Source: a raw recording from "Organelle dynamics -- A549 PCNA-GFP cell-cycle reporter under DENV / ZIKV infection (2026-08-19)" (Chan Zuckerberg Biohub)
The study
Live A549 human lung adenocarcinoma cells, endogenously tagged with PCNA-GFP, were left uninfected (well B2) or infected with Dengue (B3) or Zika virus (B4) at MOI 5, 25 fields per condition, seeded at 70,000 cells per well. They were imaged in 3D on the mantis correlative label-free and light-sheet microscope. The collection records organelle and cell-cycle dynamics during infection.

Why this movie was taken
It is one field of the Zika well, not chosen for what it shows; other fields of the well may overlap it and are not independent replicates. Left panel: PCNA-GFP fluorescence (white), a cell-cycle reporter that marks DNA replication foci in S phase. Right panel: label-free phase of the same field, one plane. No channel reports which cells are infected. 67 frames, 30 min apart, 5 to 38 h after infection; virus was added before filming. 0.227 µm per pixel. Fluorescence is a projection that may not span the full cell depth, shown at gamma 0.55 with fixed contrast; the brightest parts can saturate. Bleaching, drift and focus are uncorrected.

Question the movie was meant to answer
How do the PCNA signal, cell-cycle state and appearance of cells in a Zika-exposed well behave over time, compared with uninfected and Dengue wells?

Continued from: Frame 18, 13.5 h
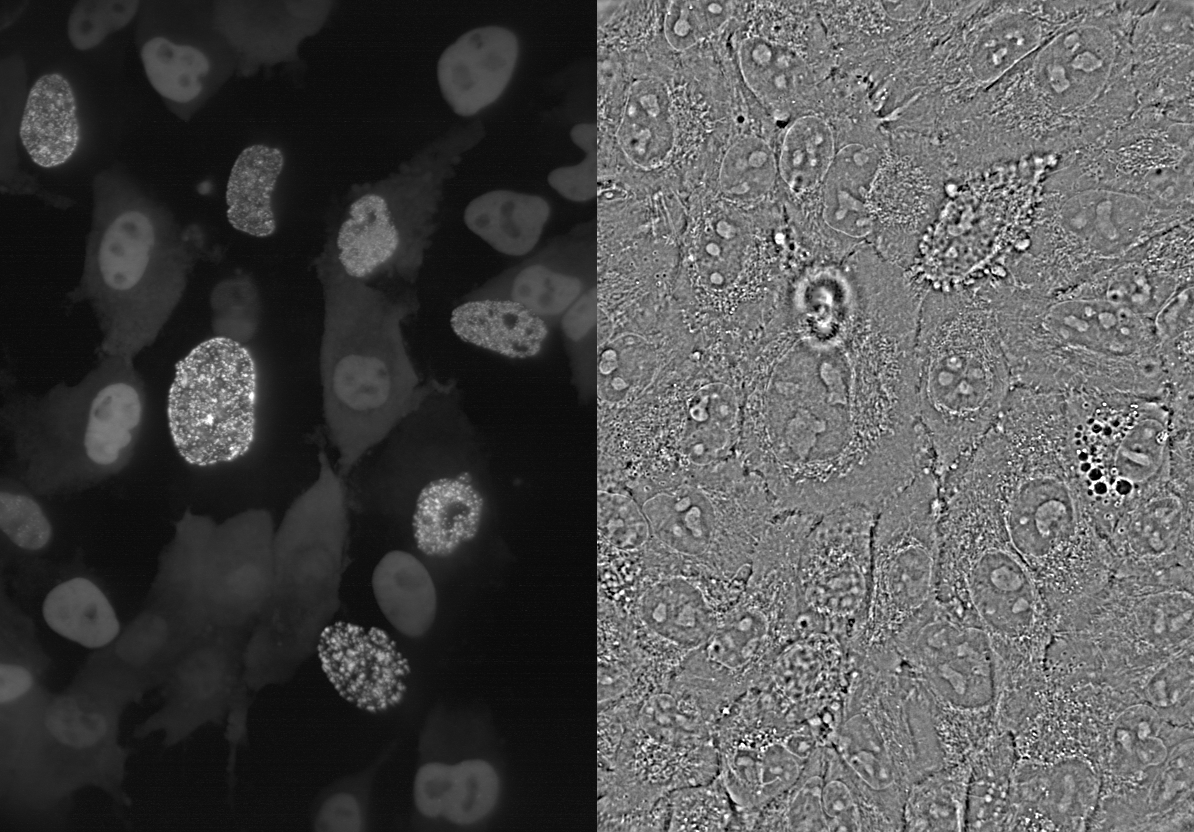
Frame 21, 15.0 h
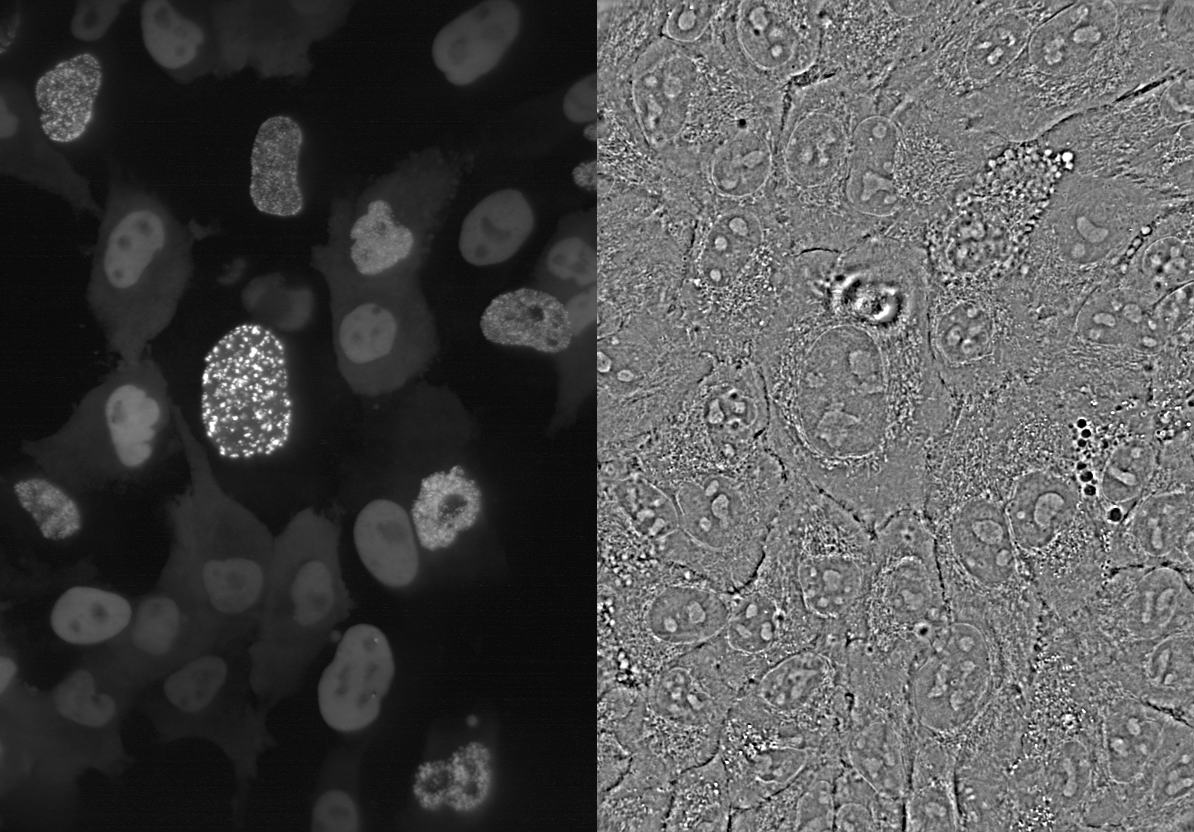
Replication keeps turning over, with cells both leaving and entering S phase. The speckled lower nucleus clusters its PCNA into coarse foci by 14.0 h, keeps only a few dots at 14.5 h and is diffuse at 15.0 h, so its last domains finished within about an hour and it is now in G2. The central nucleus exchanges its dense speckle for large, separate foci on a darker nucleoplasm, consistent with progress toward late S about 10 h after it was first seen replicating. The left-edge nucleus becomes focal by 14.0 h and the bottom lobed nucleus by 14.5 h, probably as origins fire.

The lower daughters flatten and regain PCNA-bearing nuclei by 14.5 h, so the earlier lag was delayed recovery, not failure. The elongated cell relaxes, then contracts again with a granular edge. Its nucleus becomes more lobed yet keeps fine foci, so it is still alive and replicating, but the repeated contractions leave its fate open. The concave nucleus stays finely speckled over 7 h after foci appeared; slow replication is possible, but Zika cannot be implicated.

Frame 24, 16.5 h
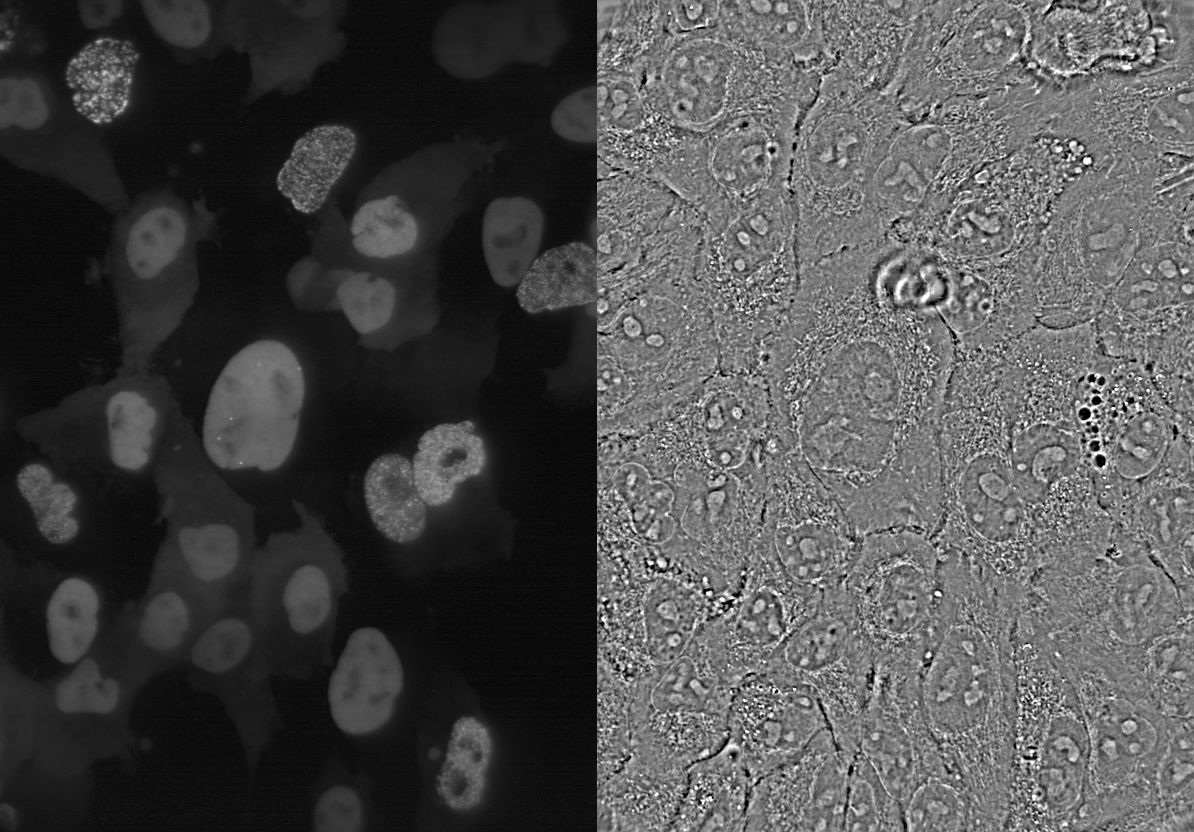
The central cell finishes bulk DNA replication: its dense, bright PCNA foci give way within 30 min to an even nucleoplasmic signal with scattered dots, which dwindle to a few by 16.5 h. Clamps have been released as the last domains complete, so this cell was slow, not arrested, with at least about 10 h in S. Its nucleus has meanwhile roughly doubled in projected area since 5 h.

The upper-right cell, which left S by about 13 h, has probably entered mitosis between 16.0 and 16.5 h. PCNA spreads dimly through its contracting, ruffled body, as expected after envelope breakdown, giving a G2 of about 3 h.

The oval nucleus beside the blebbed one enters S, with faint specks at 16.0 h and clear foci by 16.5 h. The upper-left nucleus coarsens, while the concave one remains speckled.

The elongated cell flattens again, though its edge stays beaded, and its lobed nucleus rounds. Its PCNA grain fades toward an even signal without passing through clear late-S clusters, so this could be S exit, a focus change or failing replication; flattening alone does not show that the cell is safe.

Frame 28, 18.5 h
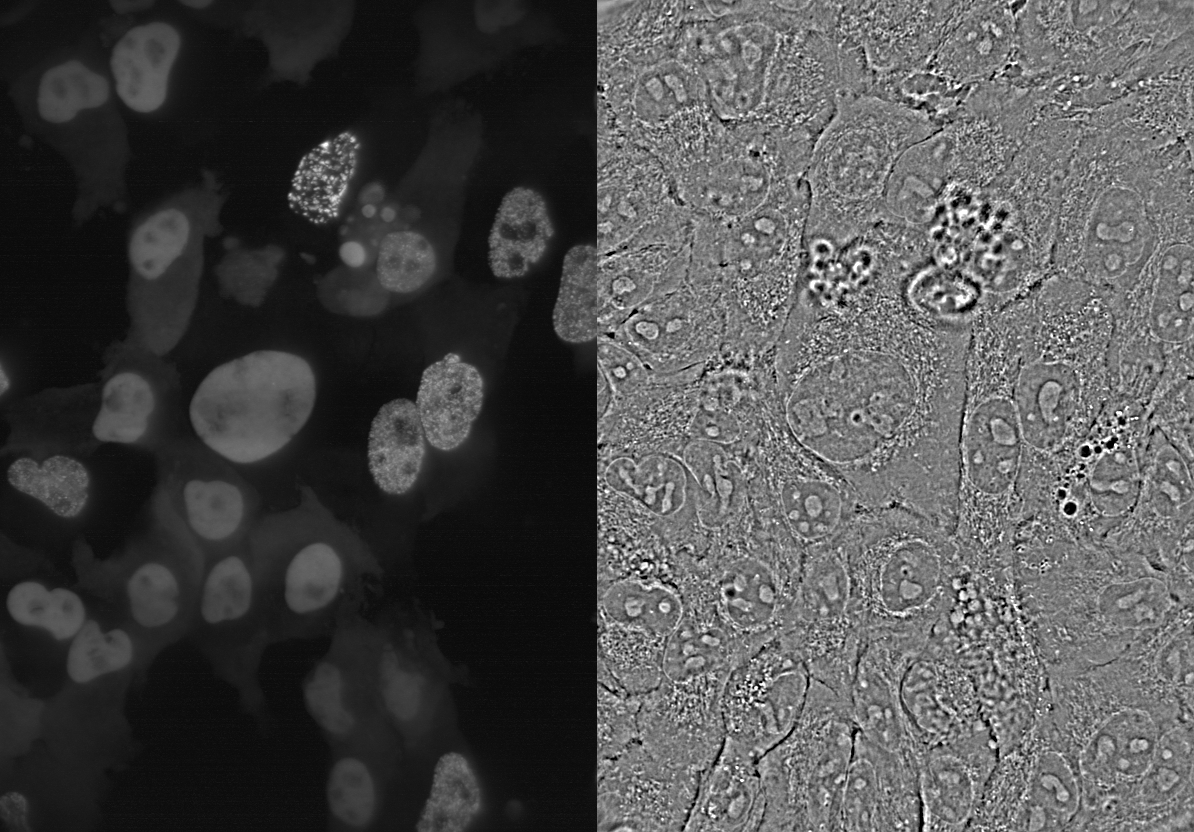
The elongated S-phase cell dies, almost certainly by apoptosis: its nucleus shrinks and brightens by 17.0 h, then is replaced by several round PCNA-bearing bodies at 17.5 h, while the cell becomes a cluster of blebs. Its repeated contractions were therefore probably an early sign of stress, and the fading PCNA grain at 16.5 h may have been collapse of replication rather than S exit. Caspases probably drive the fragmentation; Zika, replication stress or unrelated damage could have triggered it.

The surrounding cells keep cycling. The lower cell, in G2 since about 15 h, rounds into an evenly filled sphere at 17.5 h and becomes two daughters by 18.0 h, with dim nuclei re-forming at 18.5 h. The upper-left nucleus passes from large late-S clusters to diffuse PCNA between 17.5 and 18.0 h. The concave nucleus finally gathers coarse, bright foci after about 11 h in S, so it is slow, not arrested. The right-hand nucleus loads foci from 17.0 h, and the nucleus touching the dead cell gains faint ones by 18.5 h, probably entering S despite that neighbour's death.

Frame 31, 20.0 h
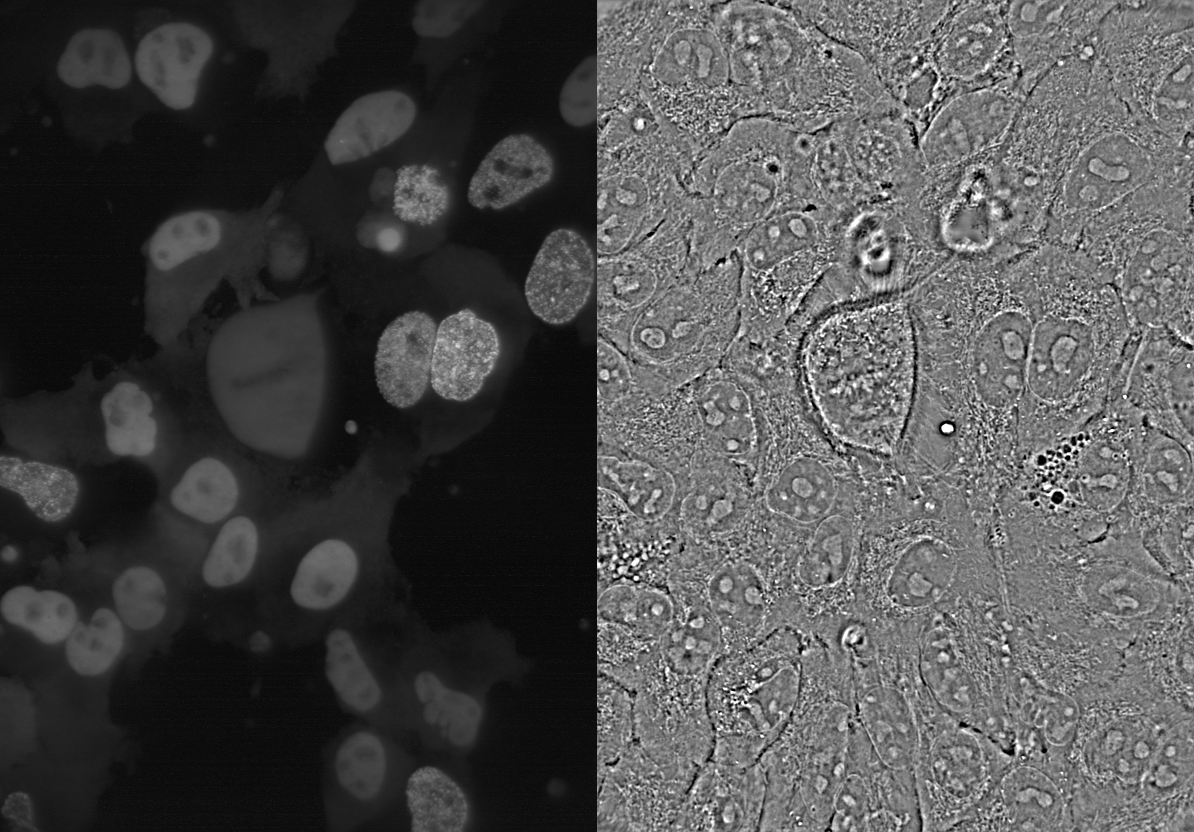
The large central cell has entered mitosis after about 3 h in G2. Its dark nucleoli fade by 19.0 h, and by 19.5 h PCNA is spilling from the nucleus into the cytoplasm as the envelope breaks down. By 20.0 h the cell has contracted, and a dark bar crosses its even PCNA, with a granular band in phase at the same place. This is most likely a metaphase plate of condensed chromosomes excluding PCNA; segregation has yet to be seen. Just above it, a cell without detectable PCNA-GFP contracts at 19.0 h and leaves two new nuclei side by side by 20.0 h, so it divided too and the reporter misses part of this population.

The concave nucleus completes its slow S phase of about 12 h: its coarse foci thin to separate clusters at 19.0 h, a few dots at 19.5 h, then diffuse PCNA. The nucleus touching the dead cell loads coarse, bright foci by 19.0 h and keeps them. This supports S entry, although such abrupt, coarse loading could also reflect DNA repair.

The lower daughters flatten and recover nuclear PCNA. The dead cell's blebs condense to fewer bodies, through detachment or perhaps uptake by neighbours.

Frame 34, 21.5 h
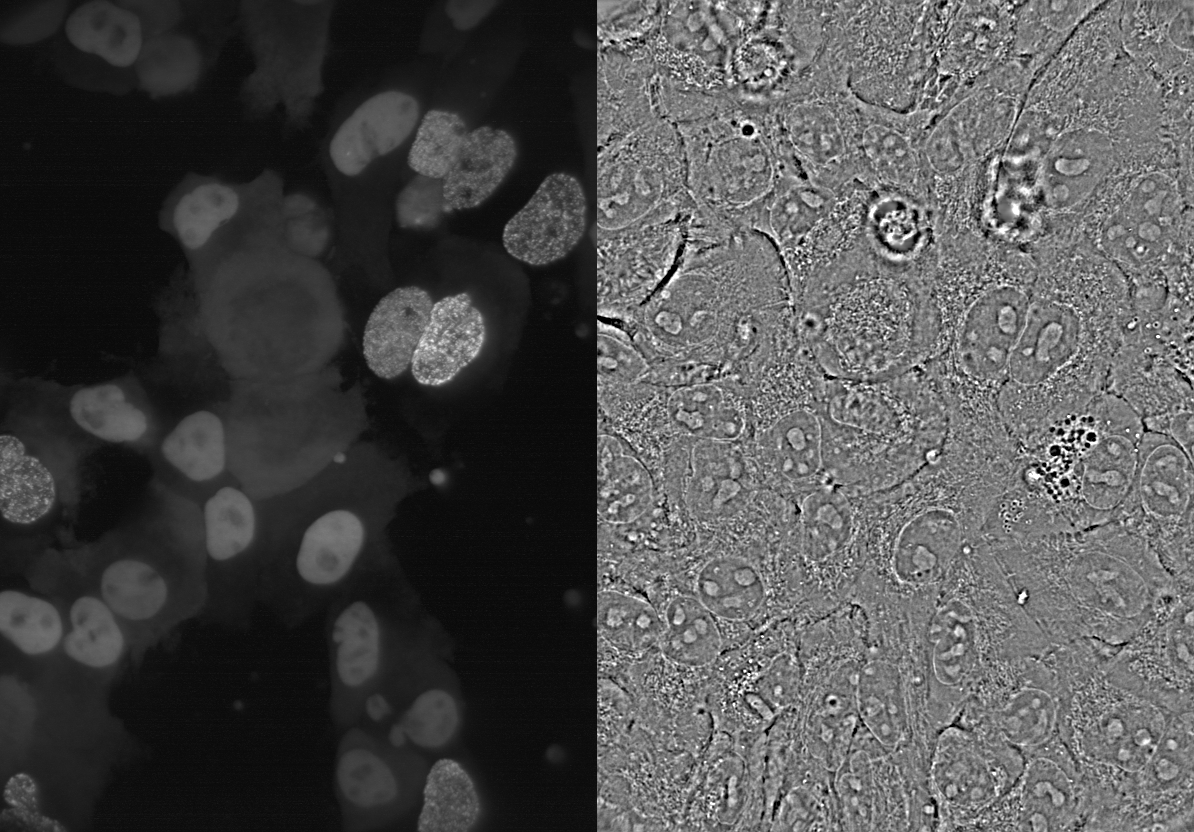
The central cell completes the mitosis suggested by its metaphase plate: by 20.5 h it is two ruffled daughters, which flatten by 21.5 h. About an hour after separation, PCNA is still dim throughout both. The upper daughter has a rounded central zone darker than its surroundings; phase shows it densely granular, so crowded organelles are probably displacing soluble PCNA there. The lower daughter already shows a nuclear outline in phase without PCNA enrichment, so its envelope has probably re-formed before import has concentrated the clamp, another slow recovery like those seen earlier.

A second cell, at the upper left, enters mitosis between 20.0 and 20.5 h. PCNA fills its angular body as the envelope breaks down, and it rounds into a sphere by 21.0 h. By 21.5 h it is smaller and refractile, probably dividing against the field edge, though two daughters are not resolved. If this is the nucleus that left S near 18 h, its G2 lasted about 2 to 2.5 h.

The nucleus touching the dead cell enlarges as its coarse foci become finer and dimmer. Its earlier coarseness may therefore have reflected compaction, which weakens the repair reading. The paired nuclei on the right continue replicating.

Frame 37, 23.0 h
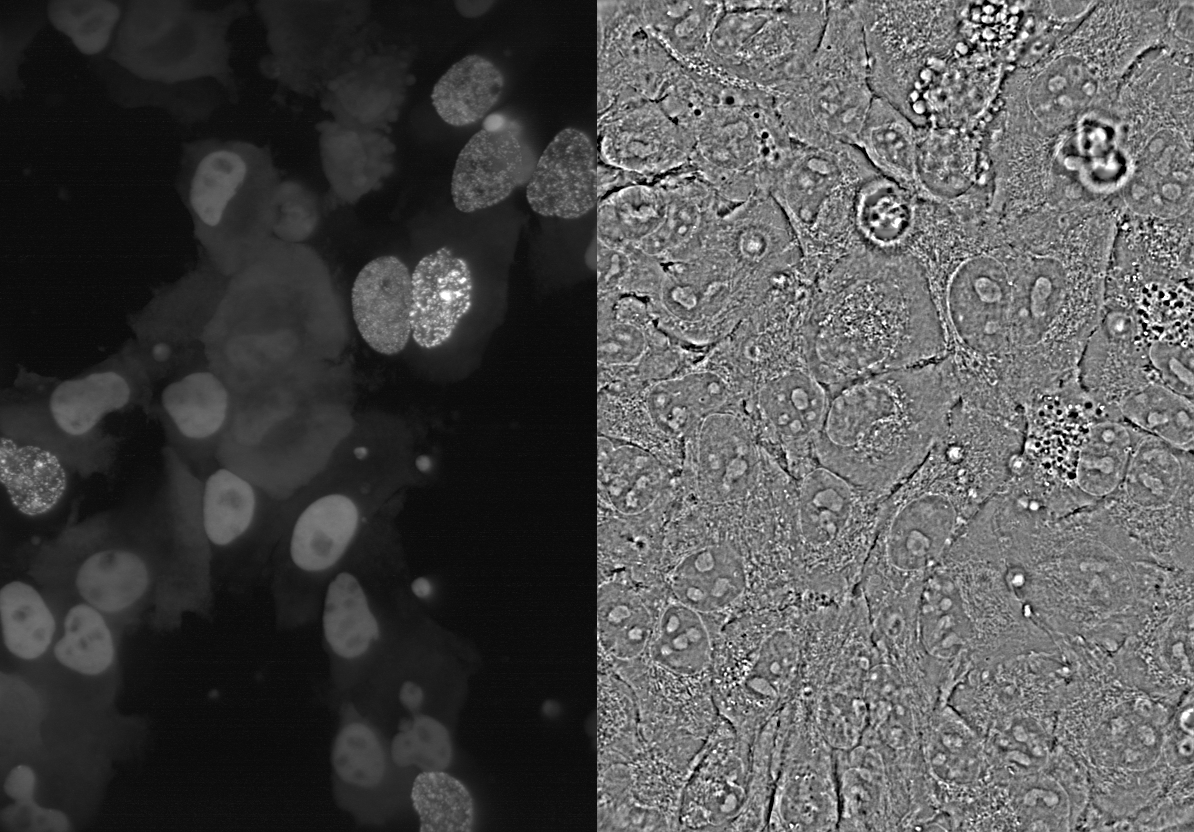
The cell above the old refractile dead body, the one with the formerly concave nucleus, divides. Its PCNA evens out and its dark nucleoli disappear by 22.0 h, it is a blebbing sphere at 22.5 h, and at 23.0 h it is two ruffled daughters. Its G2 lasted about 2 to 2.5 h, so a 12 h S phase did not prevent division.

In the touching pair of replicating nuclei, the right one gathers its foci into large bright clusters, moving toward late S, while the left stays finely speckled. They are clearly not synchronised. The left-edge nucleus also coarsens. The lobed nucleus at the lower-left corner holds a few large late-S clusters until 22.5 h, then even PCNA with visible nucleoli at 23.0 h, so it has most likely finished S.

The central daughters still lack strong nuclear PCNA about 2.5 h after separating: faint, irregular nuclei lie pressed beside the granular zones. The upper-left mitotic cell has flattened, and the nucleus now outlined in phase is darker for PCNA than its cytoplasm, so recovery lags there too. In other work, Zika replication vesicles in A549 cells cluster on one side of the nucleus [PMC13288479]; that could explain such zones, but infection is unmarked here.

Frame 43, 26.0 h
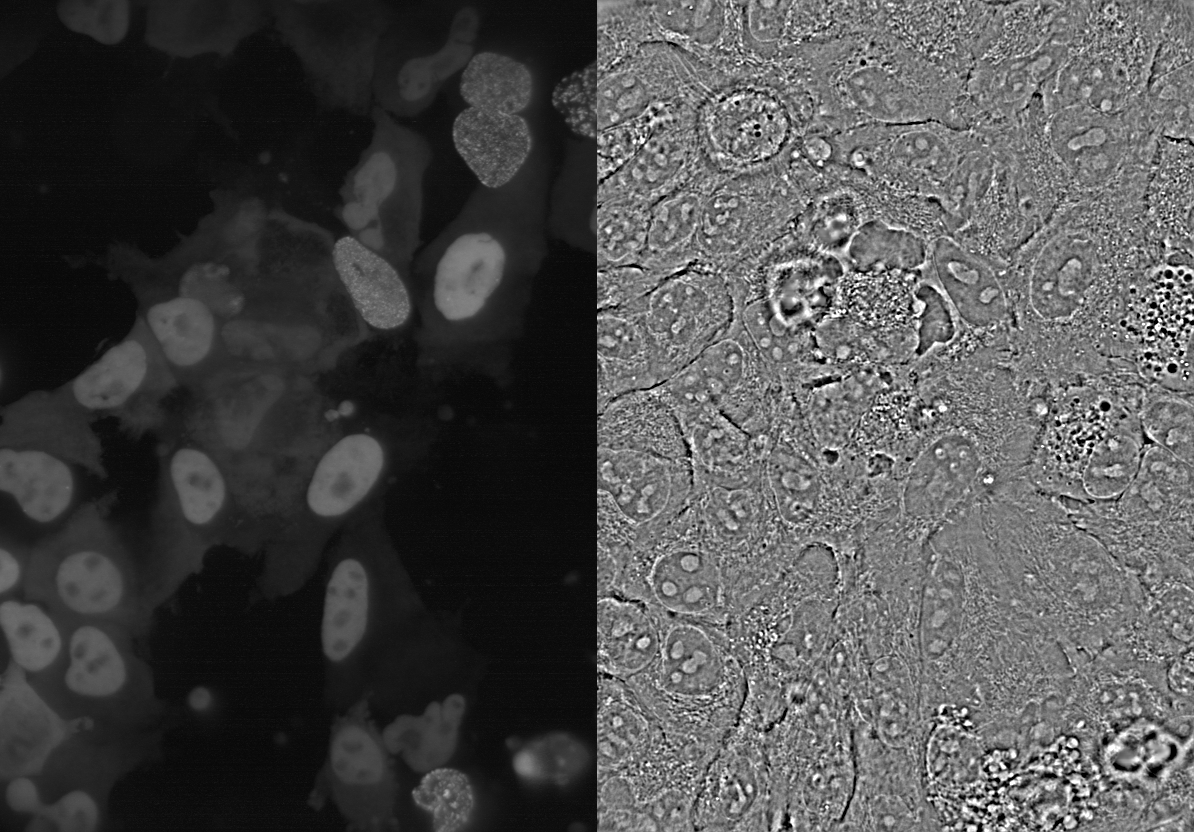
Two cells finish S while stress signs mount around them. The right nucleus of the touching pair keeps its late-S clusters until 24.5 h, holds scattered dots at 25.0 h, only two or three at 25.5 h, and is diffuse by 26.0 h; the left-edge nucleus also becomes largely diffuse by 25.5 h.

A neighbour with diffuse PCNA, so outside S, dies: its nucleus compacts at 23.5 h as the cell blebs, then fragments by 24.0 h, almost certainly apoptosis. At the bottom, an S-phase nucleus turns small and irregular as its cell blebs at 26.0 h, probably another death beginning.

The daughters born at 23.0 h regain nuclear PCNA within about 1 to 1.5 h, with lobed nuclei. The central daughters have only faint, irregular nuclei after 5.5 h, so their delay is much longer. By 26.0 h smooth, PCNA-poor spaces border the upper one's granular centre, either vacuoles or retraction gaps. In other work, Zika assembles an ER-derived compartment beside the nucleus [PMC13517270] and vacuolates neural progenitors [PMC7697661]; either is possible here, not shown.

